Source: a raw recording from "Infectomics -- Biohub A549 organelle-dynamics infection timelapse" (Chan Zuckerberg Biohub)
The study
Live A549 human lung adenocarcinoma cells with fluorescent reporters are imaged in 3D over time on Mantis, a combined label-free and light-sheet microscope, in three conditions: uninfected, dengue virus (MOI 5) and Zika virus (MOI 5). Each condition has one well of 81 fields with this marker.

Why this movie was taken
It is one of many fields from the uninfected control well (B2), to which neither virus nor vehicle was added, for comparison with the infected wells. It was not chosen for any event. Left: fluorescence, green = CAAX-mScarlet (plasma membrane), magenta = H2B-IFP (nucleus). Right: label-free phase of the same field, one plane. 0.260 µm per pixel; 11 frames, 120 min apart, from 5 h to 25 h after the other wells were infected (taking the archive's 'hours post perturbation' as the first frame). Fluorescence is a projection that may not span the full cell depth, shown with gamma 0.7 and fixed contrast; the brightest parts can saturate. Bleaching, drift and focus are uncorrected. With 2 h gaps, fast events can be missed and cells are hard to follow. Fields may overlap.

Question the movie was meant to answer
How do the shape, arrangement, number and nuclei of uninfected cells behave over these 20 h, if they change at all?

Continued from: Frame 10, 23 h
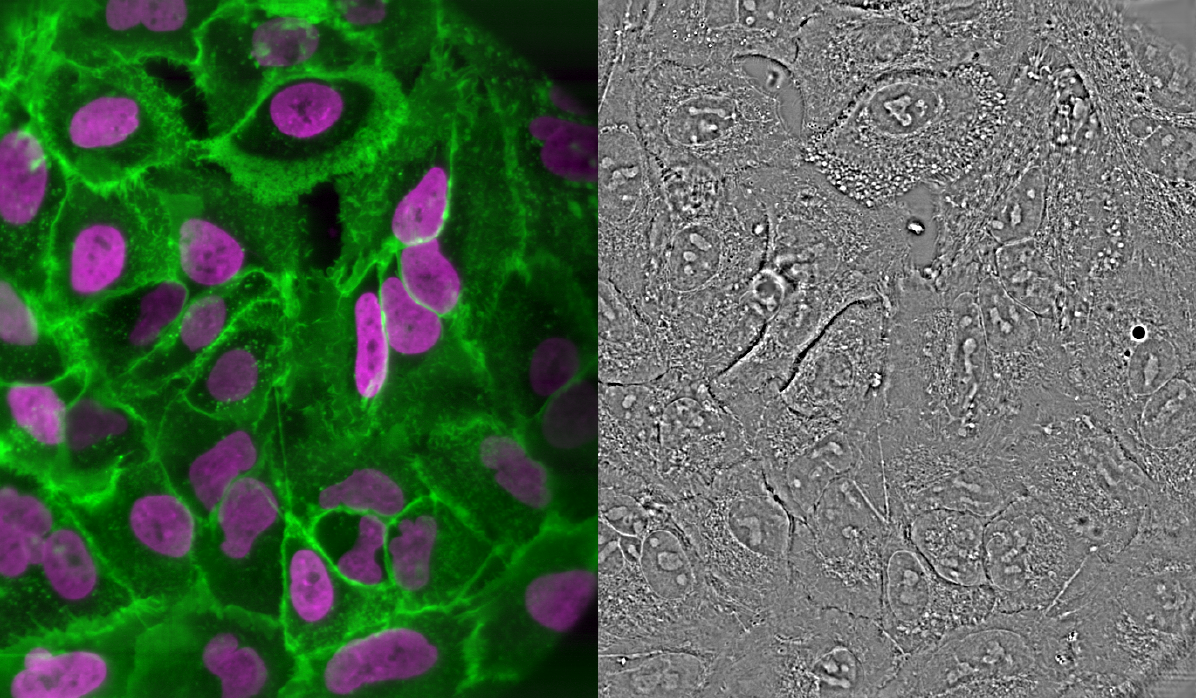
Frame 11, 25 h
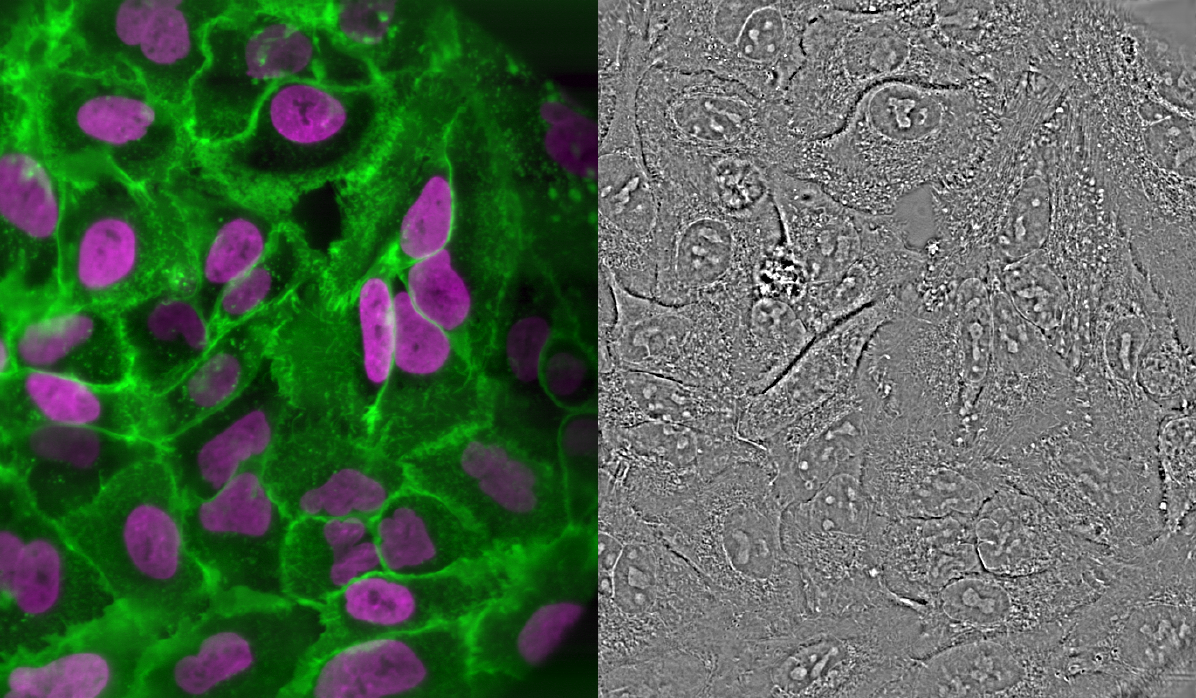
The sheet is nearly confluent at the end of the series. The upper hole has closed, and the slit has become a shorter, rounder opening. The small cell beside the slit has crawled about 14 µm toward it, its ruffled edge now at the margin.

The spindle cell has lost its taut rear thread and lies flattened sideways, its nucleus about 18 µm along. Its last rear attachment has probably been released, letting it turn within the crowded layer.

The dim nuclei remain similarly faint and have separated to about 43 µm, supporting sister cells that respread; one is now indented. In the 21 h pair, the bent nucleus now appears as two or three lobes, and its cell no longer has a rounded outline. Lobing persists as this daughter spreads, though a micronucleated or damaged nucleus is possible.

A granular body with CAAX puncta but no clear H2B lies beside the upper dim nucleus. A rounded body has been seen in phase among these cells since 17 h, so it is probably a loosely attached dead cell or debris rather than a product of this interval. I see no mitotic figure. Over 20 h these uninfected cells migrated, divided and filled most of the gap, so lobed nuclei alone would not indicate infection.

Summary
Uninfected A549 cells form a sheet that fills open space by actin-driven spreading and crawling, while division adds cells. At 5 h the sheet had a large gap, about 4,000 µm² in all, which shrank to roughly half by 9 h. From 9 h a spindle-shaped cell crawled through it, with a broad lamella ahead and an anchored tail behind. By 15 h a neighbour that had earlier retracted was spreading a sheet across the gap, and it reached the other side by 17 h. The remaining holes shrank unevenly until one small opening of about 100 µm² was left at 25 h.

Two cells with condensed chromosomes at 17 h had each been replaced by paired nuclei at 19 h, and a third, cut off by the field edge, was probably in mitosis with them. Another division probably fell between 19 and 21 h, and a probable prometaphase cell at 21 h was followed by two dim nuclei at 23 h. An earlier division, before 7 h, is likely but less certain. Daughters respread within about one frame interval. The large multilobed nucleus persisted without fragmenting, while some other lobed nuclei smoothed out.

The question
The movie answers it partly. Shape and arrangement clearly changed: comparing 5, 15 and 25 h shows cells elongating, retracting, respreading and packing into a nearly confluent layer. Number rose, from very roughly two dozen nuclear profiles to about 35. Division contributed (17–19 h most clearly; 21–23 h probably), but the divisions I could identify do not explain the whole rise. Several nuclei also entered across the field edges, and some divisions may have been missed. Nuclei changed shape, lobed, smoothed and separated after mitosis. H2B signal fell across the sheet, most steeply from 5 to 7 h, and did so in two other uninfected fields, so dimming alone says little about any one nucleus. I saw no convincing apoptosis, although the rounded or granular body seen from 17 to 25 h leaves death possible. One field, 2 h gaps and limited depth prevent reliable division or death rates.

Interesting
1. Nuclear lobing is variable and may be reset at mitosis. A bilobed nucleus looked oval by 15 h, its cell was probably in mitosis at 17 h, and the daughter nucleus in view was lobed again from 19 h. The nuclei formed in the two clear divisions were also lobed or dented at 19 h, and a daughter nucleus first seen at 21 h bent and then lobed by 25 h. Envelope re-formation, crowding, a soft lamina or missegregation could cause this. I am moderately sure of the shape change, but rotation could mimic some of it. Full 3D imaging with lamin and centromere markers would test it.

2. Some mitotic cells may round incompletely. The earlier-stage cell at 17 h and the probable prometaphase cell at 21 h stayed elongated. In other cells, rounding requires focal adhesions to be dismantled at mitotic entry [PMC9106588]. These two may simply have been caught early, or adhesion or neighbours may restrain rounding. Confidence is low to moderate. Imaging every few minutes with tubulin and adhesion markers, at different densities, would decide.

3. Rear adhesion may sometimes limit migration, but the evidence is mixed. The spindle cell slowed to about 10 µm per interval with its tail anchored, then moved about 22 µm as the tail released at 17 h. However, it had already moved about 25 and 20 µm per interval with the tail attached, and it slowed to about 5 µm after release. Tail tension may matter only once the cell is fully stretched, or neighbours may pull or block it. Confidence is low, from one cell. Laser-cutting tails, or imaging paxillin with traction forces, would test cause.

